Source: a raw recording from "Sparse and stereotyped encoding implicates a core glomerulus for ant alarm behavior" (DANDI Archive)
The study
The authors image odour-evoked calcium signals in the antennal lobe, the brain's first smell centre, of living clonal raider ants (Ooceraea biroi). They ask how alarm pheromones are represented across its glomeruli and how alike this is between individuals.

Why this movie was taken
It is one of many recordings in the unilateral alarm pheromone set; others use different alarm pheromones, general odorants or a paraffin oil control. A 92-99-day-old adult worker (ObirOrco-QF2, 15xQUAS-GCaMP6s) received the alarm pheromone 4-methyl-3-hexanol (48%) from 2.3 to 7.3 s. GCaMP6s in olfactory sensory neuron axons brightens as calcium rises. Two-photon imaging of the right lobe; up is lateral, right is anterior, though the picture may be rotated or mirrored. Left: fluorescence, dim planes brightened. Right: rise over the first two volumes, black 0% or less to white +156%; falls are not shown. Both are maximum projections of 8 of 33 planes (35-140 µm deep, 15 µm apart), so depth is lost. 40 volumes, about 1.2 s apart, 0-47.18 s; 0.385 µm per pixel. Sideways shifts were corrected per plane; depth drift and bleaching were not, and movement can cause speckle, patches or bright edges at right.

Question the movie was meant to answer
Does fluorescence in the antennal lobe change around the odour pulse and, if so, where, when and for how long, as distinct from tissue movement?

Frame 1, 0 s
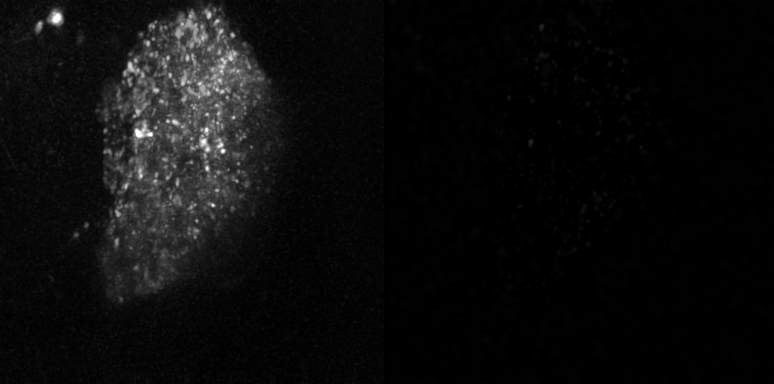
The antennal lobe is at rest, two seconds before the alarm pheromone arrives. Its labelled parts are the axons of Orco-expressing olfactory sensory neurons, whose cell bodies sit in the antenna. In insects generally, neurons sharing an odorant receptor converge on the same glomerulus, a ball of synapses where they excite projection neurons and interact with local interneurons; clonal raider ants have roughly 500 glomeruli. Odour opens receptor-Orco channels, spikes travel to the lobe, and calcium entering the terminals brightens GCaMP6s. The pulse of 4-methyl-3-hexanol will test which terminals respond, and for how long.

For now the lobe shows resting fluorescence: a dense, granular neuropil, probably packed axon branches and terminals, with sharp boundaries between individual glomeruli hard to see because depths are merged. The brightest grains could hold more sensor or resting calcium, or be autofluorescent, so brightness here does not mean odour activity. The change map holds only faint scattered specks and no glomerulus-sized patch. That quiet is partly built in, since this volume helps define the baseline, and the specks fit noise or slight tissue movement. A real response should brighten a compact, glomerulus-sized territory after odour onset, without edges shifting.

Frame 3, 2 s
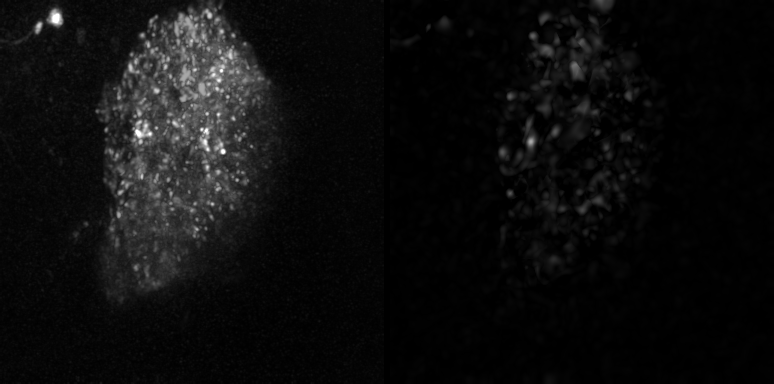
The brain has probably shifted in depth just as the pheromone pulse begins, so this first change cannot be credited to the sensory axons alone. This third volume starts about 0.1 s after the valve time and is the first outside the baseline. Small blobs, streaks and curved rims now brighten across much of the lobe, strongest near its posterior edge, whereas the preceding volume was almost quiet. Outside the lobe, a thin process comes into view beside the bright cell-like body while small spots farther along the margin fade, and grains within the lobe also rearrange. Calcium would not make structures swap in and out like this; tissue sliding through the widely spaced planes would.

A muscle contraction or a reaction to the odour or airflow could have moved the brain, but that is a guess. Some compact patches may be early calcium entry into terminals; they would need to persist in place while the surrounding anatomy stays still.

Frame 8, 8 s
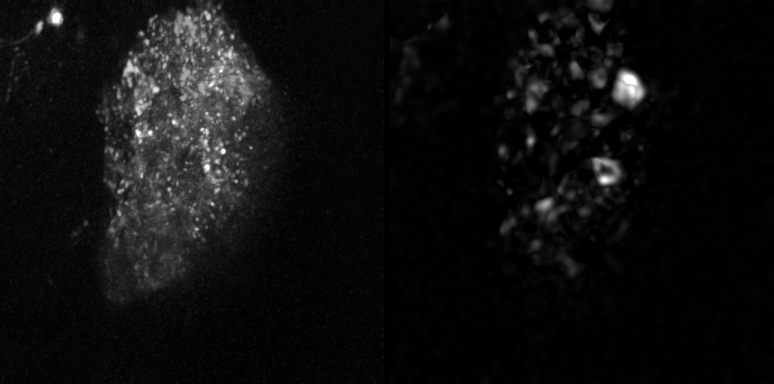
Sensory axons in a few glomeruli are now probably responding to the alarm pheromone: three glomerulus-sized territories brighten in place, as calcium entering the terminals would make them. A posterolateral one leads, clear at 6 s and strongest in the change map at 7 s; the map then shows less of it, but its plain fluorescence stays about 30% above the start at 8 s, so it has not switched off. The ring midway along the lobe's anterior half is barely traceable at 6 s, then clear at 7 s. The compact patch at the anterolateral margin appears at 7 s and strengthens by 8 s, about a second after the valve closed. The lag of several seconds probably combines odour travel to the antenna with the build-up of spiking and calcium. In honeybees, sensory terminals fill mainly a glomerulus's outer shell (PMC3807565), which could explain the ring.

A repeat of this pheromone in the same ant lights up the same three territories, posterolateral first, which argues against chance movement. A posteromedial patch that sharpens only at 8 s does not recur there, so it is less certain. Speckle and spots outside the lobe at 6 s, and a faint process there at 8 s, show some shift persists.

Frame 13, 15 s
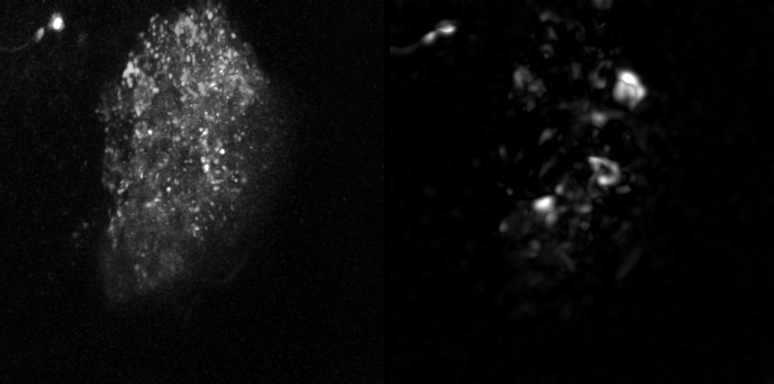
The sensory terminals keep a raised calcium signal well after the valve closes, which strengthens the case for an odour response. The anterolateral glomerulus peaks at about 10-11 s, roughly 2-4 s after closure, then eases but is still bright at 15 s. The ring holds its place and dims only slightly. The posterolateral territory flares in the change map at 10 s and then lingers with a changing outline, yet its plain fluorescence stays steadily about 30% above the start until 13 s before easing by 15 s; calcium probably stays high there while slight movement reshapes the patch. The posteromedial patch strengthens by 11-12 s and stays, so it is a possible further responder.

GCaMP6s decays slowly, but probably not slowly enough to explain all of this. Odour lingering in the airflow or antennal sensilla, or continued firing, could prolong it. The different time courses may reflect receptors with different sensitivity or adaptation.

At 15 s the process outside the lobe brightens abruptly, probably from another depth shift, so the ring's slight change of shape then need not be neural.

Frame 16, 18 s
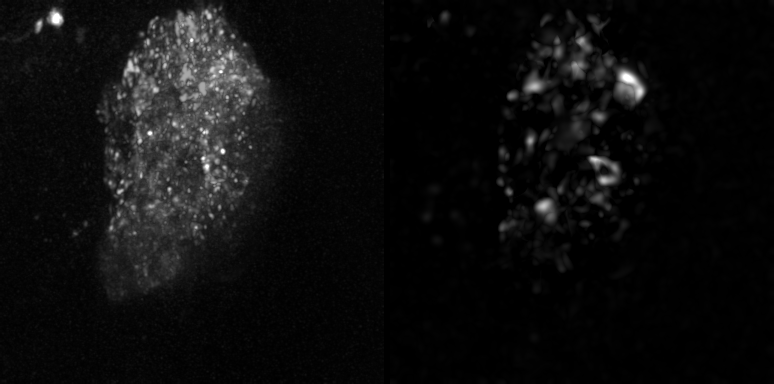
The sensory terminals are still holding raised calcium about 11 s after the valve closed, but the signal is subsiding. The anterolateral territory loses brightness mainly in its main body while its lateral cap stays bright. A sharp seam divides the two, so they probably lie in different planes: two depths of one glomerulus, or two neighbouring glomeruli. The posteromedial patch loses about a third of its brightness between 16 and 18 s, and the ring eases more gently.

The brain's own movement now offers a useful test. The process outside the lobe is bright at 15 s, weak at 16 s, bright at 17 s and nearly gone at 18 s, as if tissue were sliding in and out of the sampled planes. These three territories do not follow that alternation, which favours calcium as their source.

Fine speckle spreads through the lateral and posterior neuropil, more likely from accumulating displacement than newly recruited axons. The posterolateral territory has lost most of its earlier rise by 16-17 s, so its terminals are probably recovering first; a compact spot flashes there again at 17-18 s, and movement could account for it.

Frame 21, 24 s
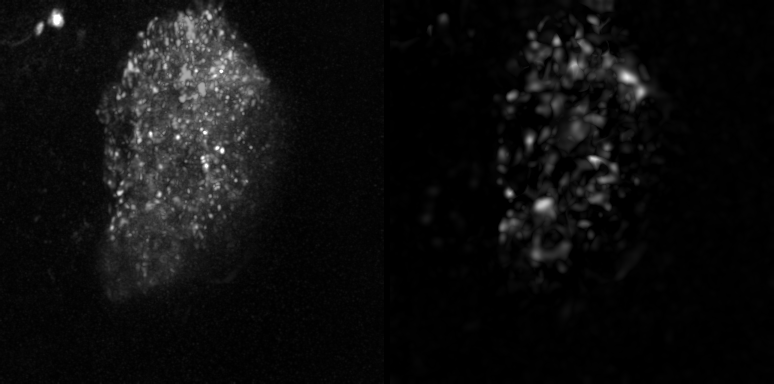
The odour response is now switching off unevenly: calcium is probably falling in two groups of sensory terminals about 17 s after the valve closed. The main body of the anterolateral territory fades steadily from 19 s, leaving mostly its lateral cap as an oblique band. The ring breaks up from 21 s, with only its lateral arc still distinct. Less firing and calcium clearance from the terminals would explain this, though tissue displacement could help fragment the ring.

The posteromedial patch hardly decays and now rivals the lateral cap. Its axons may keep firing, but a lasting depth offset could look the same, so I cannot be sure it responded to the odour.

The posterolateral territory, an early responder, has little steady signal left: its patch vanishes at 19-21 s, returns at 22-23 s and weakens again, which fits tissue moving through the planes better than renewed calcium entry. The central haze also comes and goes, and the curved patch medial to the posteromedial one appears only at 24 s, amid renewed speckle, so neither counts as new activity.

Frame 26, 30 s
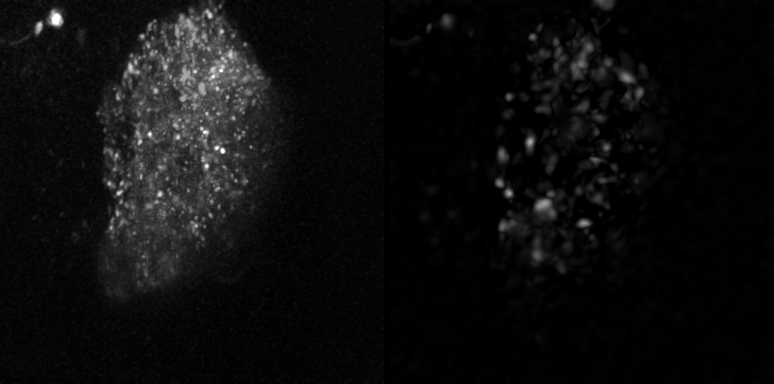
The odour response is now close to ending in two groups of sensory terminals, about 23 s after the valve closed. The anterolateral cap holds its brightness until about 27 s, then is much weaker at 28 s, partly recovers at 29 s and is dim by 30 s. Calcium clearance as firing stops probably drives the overall fall, but the dip and recovery suggest brain movement on top of it. The ring's remaining lateral arc thins to a faint line, having kept its place.

The posteromedial patch has begun to dim by 30 s but stays among the strongest signals. Its axons may adapt more slowly or keep firing, yet small spots along the posterior margin also persist, as a lasting depth offset would produce, so it remains only a possible responder.

A spot anterior and medial to it is bright at 27 and 30 s but weak between, and the central haze returns at 28 s then nearly vanishes; both fit movement. The wider dimming at 30 s may reflect tissue sliding back toward its baseline depth, or bleaching.

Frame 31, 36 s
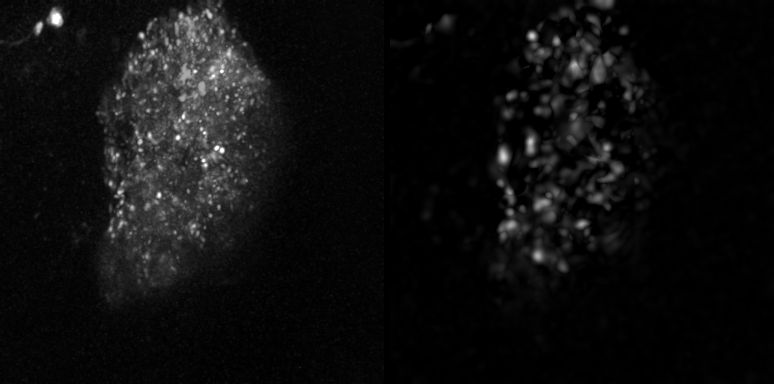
The odour response is now nearly lost in the brain's own movement: calcium in the responding terminals has probably almost recovered, about 29 s after the valve closed. The anterolateral cap and the ring's arc brighten together at 31 s, the arc thickening into a hook, but by 33 s the cap is dimmer and the hook has broken up. GCaMP6s would rarely fall that fast, so a depth shift fits better than renewed firing. By 36 s only fragments of the cap remain.

The posteromedial patch dims after 31 s and no longer stands out from its neighbours, though its fluorescence stays above where it began. This resembles a slowly ending response, but shifting depth could also shape it.

Patchy brightening spreads through the lobe from 34 s, when an oblique strand at its anteromedial margin brightens for one volume, as it did faintly at 10, 15 and 21 s; the same displacement has therefore recurred since the odour response itself. The spot anterior and medial to the posteromedial patch keeps flickering, and posterior margin spots brighten. All this suggests tissue sliding through the planes; the reversal argues against bleaching as the main cause of the 30 s dimming.

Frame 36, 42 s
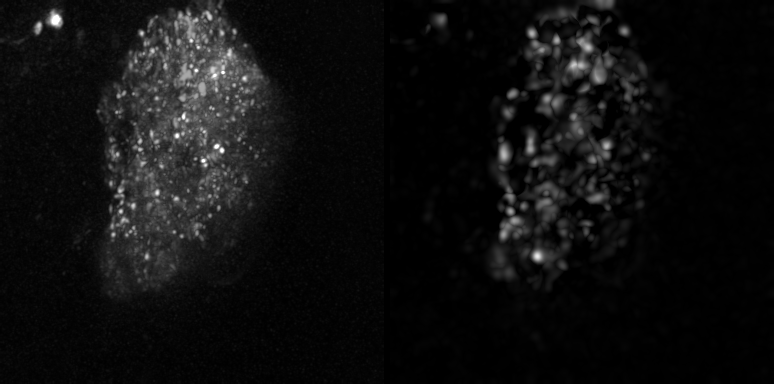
The odour response does not visibly return: about 35 s after the valve closed, the sensory terminals are probably close to resting calcium, and brain movement dominates what still changes. Neither the ring nor the solid anterolateral territory re-forms.

The clearest test comes at 40 s. The oblique strand at the anteromedial margin, faint at 39 s, becomes bright even in the plain fluorescence and is gone by 41 s. In that same volume a drop-shaped patch in the lateral neuropil disappears, to return at 41 s, while a curved patch near the medial end brightens and then shrinks. Separate glomeruli would hardly switch in step with a structure outside the lobe, so tissue probably slid through the planes and back. The strand's return after 34 s suggests recurrent movement, perhaps from muscles of the head or gut.

Spots along the posterior margin persist throughout, as a lasting depth offset would leave them. Weak residual calcium could still be hidden beneath this speckle.

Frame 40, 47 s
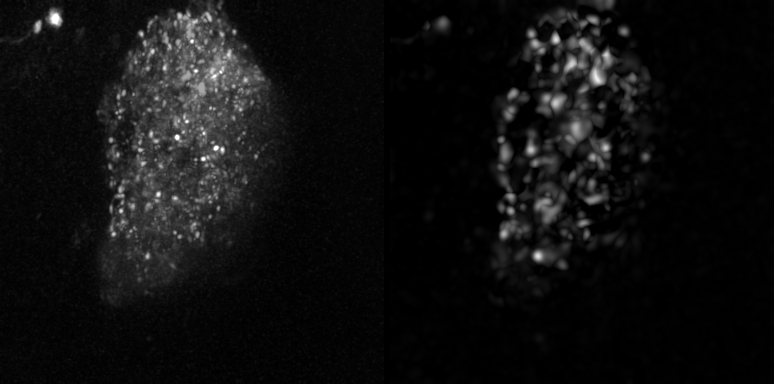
Brain movement still accounts for most of the change as the recording ends, and the sensory terminals show no clear new odour response 40 s after the valve closed. The 40 s test repeats: at 44 s the strand at the anteromedial margin brightens in the plain fluorescence as the lateral drop-shaped patch weakens; the strand then fades by 46 s as the patch returns. This opposite switching again fits tissue sliding through the planes and back.

The central haze strengthens at 45 s and holds to 47 s, about the size of a glomerulus. A late rise in calcium is possible, but its earlier flickering and its appearance during this shift make displacement likelier. The posteromedial neuropil also brightens into a curl, probably for the same reason.

Overall, calcium probably rose in three groups of terminals from about 6-8 s: first the posterolateral territory, which had largely recovered by 16-17 s, then the ring and the anterolateral territory. The anterolateral one was the brightest, peaked at 10-11 s and, like the ring, subsided over roughly 20 s. The posteromedial group remains uncertain, and movement hides the exact end.

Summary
Orco-expressing sensory axons carry odour signals from the antenna into the antennal lobe, where, in insects generally, axons sharing a receptor converge on one glomerulus and excite projection neurons. Calcium entering their terminals brightens GCaMP6s. At 0 s the lobe was at rest. At 2 s, as the pheromone valve opened, widespread speckle appeared along with a process outside the lobe, so tissue had probably shifted in depth. From 6-8 s three glomerulus-sized territories brightened in place: a posterolateral one first, then a ring in the anterior half and a solid territory at the anterolateral margin. The last was brightest and peaked at 10-11 s, 2-4 s after the valve closed. The posterolateral signal had largely gone by 16-17 s; the other two were fading by 24 s, and only fragments of the anterolateral cap remained at 36 s. Ending spikes and calcium clearance probably explain this decline. A posteromedial patch rose by 8-12 s and dimmed after 31 s, but movement may explain part of it. By 47 s displaced tissue dominated the change map.

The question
The movie answers largely yes for where and when, less well for how long. Fluorescence probably rose with calcium in three sensory-terminal territories, all absent at 0 s and raised by 8 s. They began near 6-7 s, during the pulse, and outlasted it: the posterolateral one until about 15 s, the others subsiding over roughly 20 s. The anterolateral territory and the ring stayed in place while the process outside the lobe came and went at 15-18 s, which favours calcium over movement. A repeat of this pheromone in the same ant lit up the same three territories but not the posteromedial patch, which stays a possible responder. With the ketone 4-methyl-3-heptanone the posterolateral territory and the ring brightened but the anterolateral one did not, so airflow alone is an unlikely cause of the anterolateral signal. Ethanol in another ant gave mostly speckle. The speckle at 2 s, the lateral and anteromedial switching at 40 and 44 s, and probably the central haze at 47 s reflect movement. This hides the exact end and any weak responses, and I have not seen the oil control for this ant.

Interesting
1. One territory looked like a ring and the anterolateral one solid at 8 s. The ring could be terminals filling a glomerulus's outer shell, as in honeybees (PMC3807565), or an effect of sampled depth. It recurs in this ant's ketone recording and, less hollow, in the repeat, so I am fairly sure it is real, but unsure why. Finer depth sampling with synaptic staining would tell.

2. The anterolateral territory answered the alcohol but not the ketone. A related study describes a glomerulus in this species with that preference (PMC11265976); whether it is this one is a guess. Its signal peaked after valve closure, and its main body faded before its lateral cap, across a seam. Odour may linger, or two neighbouring glomeruli may adapt differently. Measuring odour at the antenna, recording from sensilla and imaging with closer planes would separate these.

3. The brain seemed to shift as the pulse began, then repeatedly later. Muscles may be reacting to odour or airflow, or this may be spontaneous; the repeat shows a similar early step, but two trials cannot link them. Filming the antennae and body through repeated odour, oil and no-air trials, alongside a calcium-insensitive marker, would test it.

